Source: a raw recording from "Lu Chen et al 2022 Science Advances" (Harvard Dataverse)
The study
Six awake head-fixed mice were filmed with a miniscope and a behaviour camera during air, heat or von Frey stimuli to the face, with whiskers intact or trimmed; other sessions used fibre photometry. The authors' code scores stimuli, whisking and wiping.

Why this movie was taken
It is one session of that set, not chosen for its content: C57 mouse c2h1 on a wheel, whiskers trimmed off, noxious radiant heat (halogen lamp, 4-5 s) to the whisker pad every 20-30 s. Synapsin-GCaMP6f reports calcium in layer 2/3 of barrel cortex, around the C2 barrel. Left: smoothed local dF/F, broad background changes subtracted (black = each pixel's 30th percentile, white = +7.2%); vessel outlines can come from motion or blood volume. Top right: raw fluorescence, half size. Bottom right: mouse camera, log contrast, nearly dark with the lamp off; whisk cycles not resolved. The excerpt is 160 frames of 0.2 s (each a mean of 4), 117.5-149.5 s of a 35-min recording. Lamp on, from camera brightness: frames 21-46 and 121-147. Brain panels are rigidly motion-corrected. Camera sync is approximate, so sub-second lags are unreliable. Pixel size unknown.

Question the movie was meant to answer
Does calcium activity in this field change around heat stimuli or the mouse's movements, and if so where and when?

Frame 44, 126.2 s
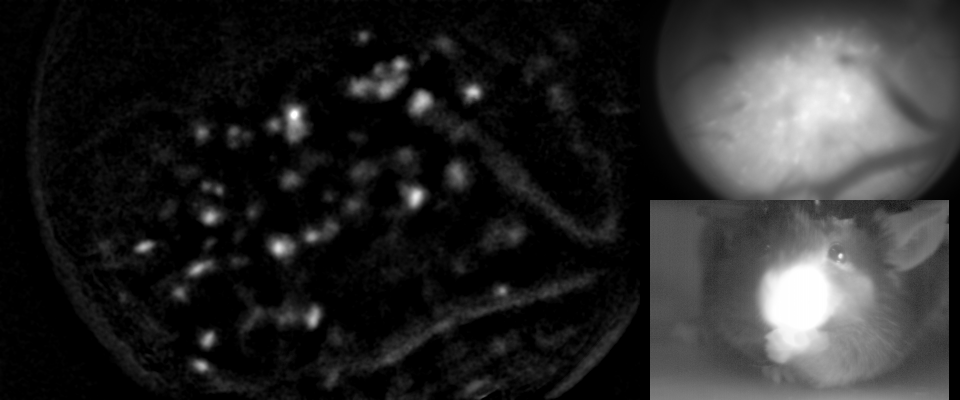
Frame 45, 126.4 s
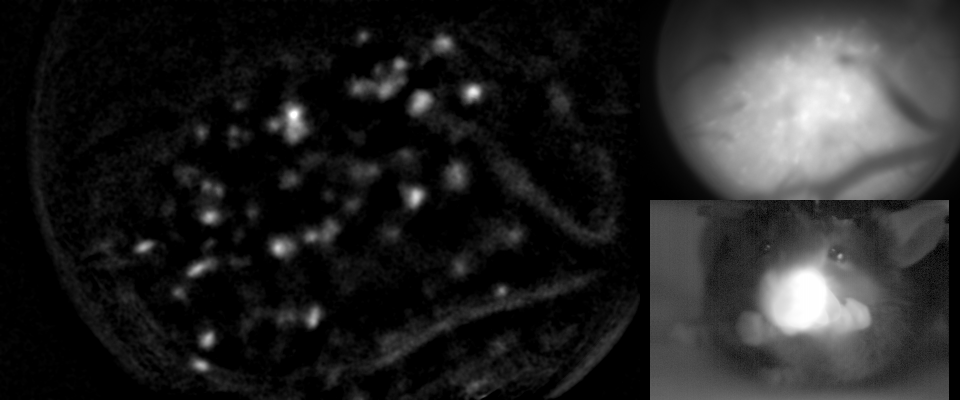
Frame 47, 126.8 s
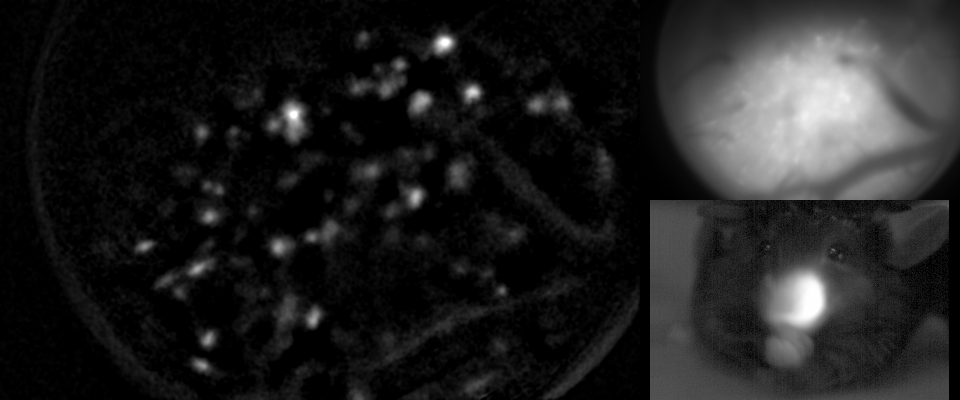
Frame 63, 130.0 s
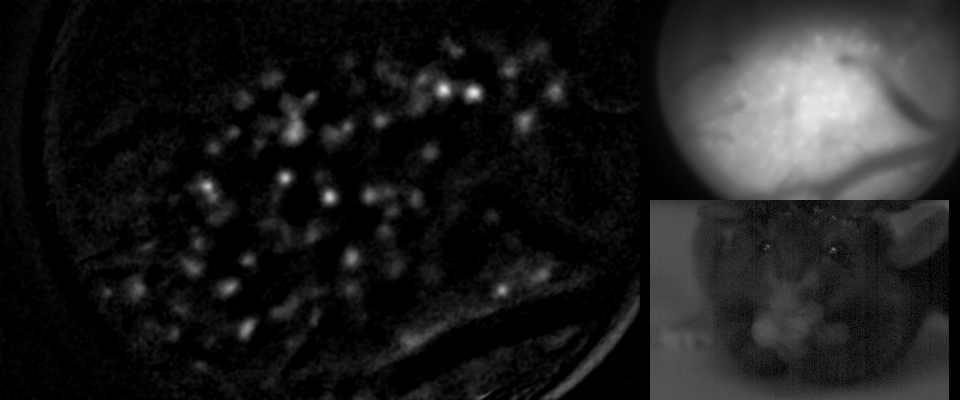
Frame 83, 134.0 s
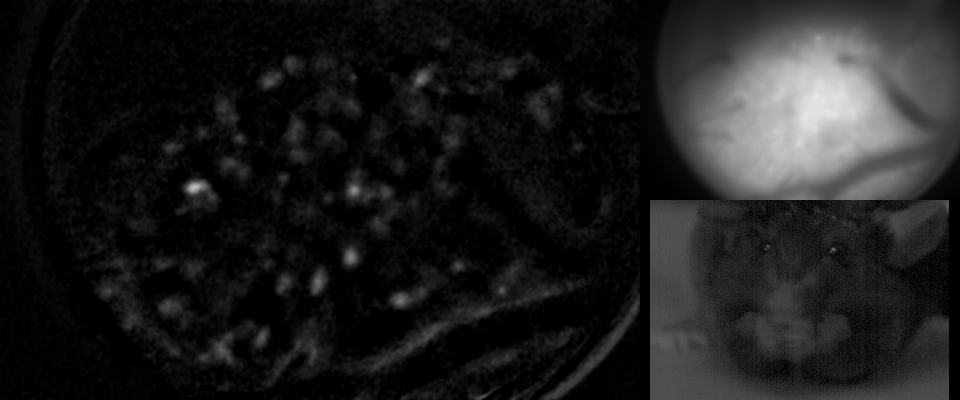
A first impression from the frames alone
Part of the pre-wipe heat ensemble returns at the same stage of the second trial. Seen: at 125.6 and 145.7 s, with the lamp on and the first paw just lifting, several spots sit at the same anatomical positions. Examples are a spot left of centre and one just right of the upper cluster. My earlier count was 8 of 28 returning spots, with about 4 expected by chance, against 1 in the pauses at 135.4 and 140.4 s. Inference: some neurons may be tied to noxious heat, to the planted posture or to wipe preparation, while most of the field turns over. The window rim is also visible again at both times, so a shared focal plane could bring back the same cells.

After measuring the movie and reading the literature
Some same brain cells return during face heating
In one mouse, about 11 of 188 spots in whisker cortex brightened in both of two face heatings, roughly when the mouse put its forepaws down; whether heat, movement or something else drives them is untested.

The missing tests come first. The clip has no lamp-off version of the same forepaw plant, no heat trial without paw movement, no resolved whisking and only two heat trials in this mouse. The cause is therefore untested.

What is seen is a partial return. Nine of the 28 brightest spots late in trial 1 are among the 28 brightest late in trial 2, where 4.2 are expected; in the pauses it is one or two. The spots rise over one to two seconds and fade slowly, as calcium does. The effect is small: map correlation is about 0.2, near the 94th percentile of window pairs, vanishes after scaling each spot by its variability, and rests on about six spots.

The return falls near the moment the mouse puts its forepaws down (frames 30-32 and 135-136). Of 188 spots, 35 and 30 brighten at the two placements and 11 do so at both, with 5.6 expected (p=0.009). In 131 well-spaced spots it is again 11, with 6.8 expected (p=0.04). Fixed delays from the lamp and from the wipe give no significant excess. The population rise pattern matches best at a lag of 105 frames, as the paws do, rather than 100, as lamp and wipe do.

Single spots are less tidy. Of 27 that rise late in both trials, 11 fit the paw lag, seven fit the lamp or wipe lag and nine fit neither. By threshold onset, five of the nine returning spots are nearer the lamp lag. A slight lamp-off paw shift and lamp-off grooming do not bring the spots back, so movement alone is not enough. Heat becoming painful and provoking the bracing remains possible, and so does chance.

Could processing have made it? The dF/F uses a 30th-percentile baseline within the excerpt, broad background subtraction, smoothing and four-frame averaging. These can blur onsets and inflate correlations between slow signals, but they would not pick the same spots 100 frames apart. One-photon imaging mixes depths, and rim and vessels move with posture. Lamp-off frames 8-20, nearer to late trial 2 in rim and vessel position, do not show the pattern, and traces stay smooth when the vessel jumps. Yet regressing out rim and vessels reduces the similarity to 0.04, so focus is unlikely rather than excluded. The 32-s excerpt limits everything to two trials.

None of five other movies shows late-heat recurrence, though most lack the same movement. Movement-onset activity in barrel cortex layer 2/3 is known (PMC6565743), as are sparse heat responses (PMC9243138). Only the recurrence of this subset is left as new. The source paper could not be reached. The deciding test is the full 35-minute session, aligned to paw placement with lamp on and off.

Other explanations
1. Heat reaching a painful level, provoking both activity and bracing. For: lamp on both times, no return at lamp-off movements; 5 of 9 onsets fit the lamp lag. Against: population lag fits lamp worse; 0 of 5 other movies. Heat latency can vary, so not excluded. About 0.25.
2. Chance among slow transients in two trials. For: static match only 94th percentile and carried by about 6 spots; spaced-spot overlap only p=0.04; other movies have equally strong best pairs at arbitrary times, and in spaced spots the largest overlaps are elsewhere, frames 44-49 with 148-150. Against: identity shuffle 0 of 2,000. About 0.2.
3. Focus or brain shift. For: rim is bright at both times; similarity falls to 0.04 after rim/vessel regression and -0.10 after ten nuisance traces, though such regression over-fits 160 slow frames; 4.3% of focus-matched pairs reach 0.18. Against: lamp-off frames 8-20 are nearer late trial 2 in rim/vessel terms (1.9-2.8 against 4.4) yet similarity is -0.06 to -0.13; the vessel jumps at the wipe while traces stay smooth. About 0.1.
4. Wipe preparation: 42/142 shares 1 spot (0.9 expected). About 0.05.

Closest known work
Nearest: PMC6565743 (opened passages): about one third of barrel-cortex L2/3 neurons (32%) rise at running onset without touch, lasting seconds. Same: area, layer, movement-onset activity. Differs: running, no heat. Left as new: only the recurrence of a small subset across two heat trials near forepaw placement.
PMC9243138 (opened passages): only a few barrel-field L2/3 neurons respond to noxious whisker-pad heat; dysgranular L2/3 responds more. Same: stimulus, area. Differs: electrophysiology; I saw no movement-tied recurrence in the passages read.
PMC10097678 (opened passages): L2/3 coding of passive forelimb movement; silencing whisker cortex did not impair discrimination. Differs: passive, other area.
PMC9485231 (abstract only): few superficial cells carry much of the touch response. Differs: touch.

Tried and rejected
Ten-trace nuisance regression: removes the similarity but over-fits, leaving large unrelated correlations. Focus-matched pairs: corr(distance, similarity)=0.07. Same-stage similarity in five other movies: none. c2h2_full matches early trial 1 with late trial 2 (0.55), both stepping epochs by eye, no movement test made. c2h4_no lamp-off match: mainly two cells. Lamp-, wipe- and lamp-off-event riser counts: a check. First shift measurement failed, redone. Correction to my first draft: of nine returning spots six, not five, start at frames 30-33 and seven, not six, at 134-136; only four do both.

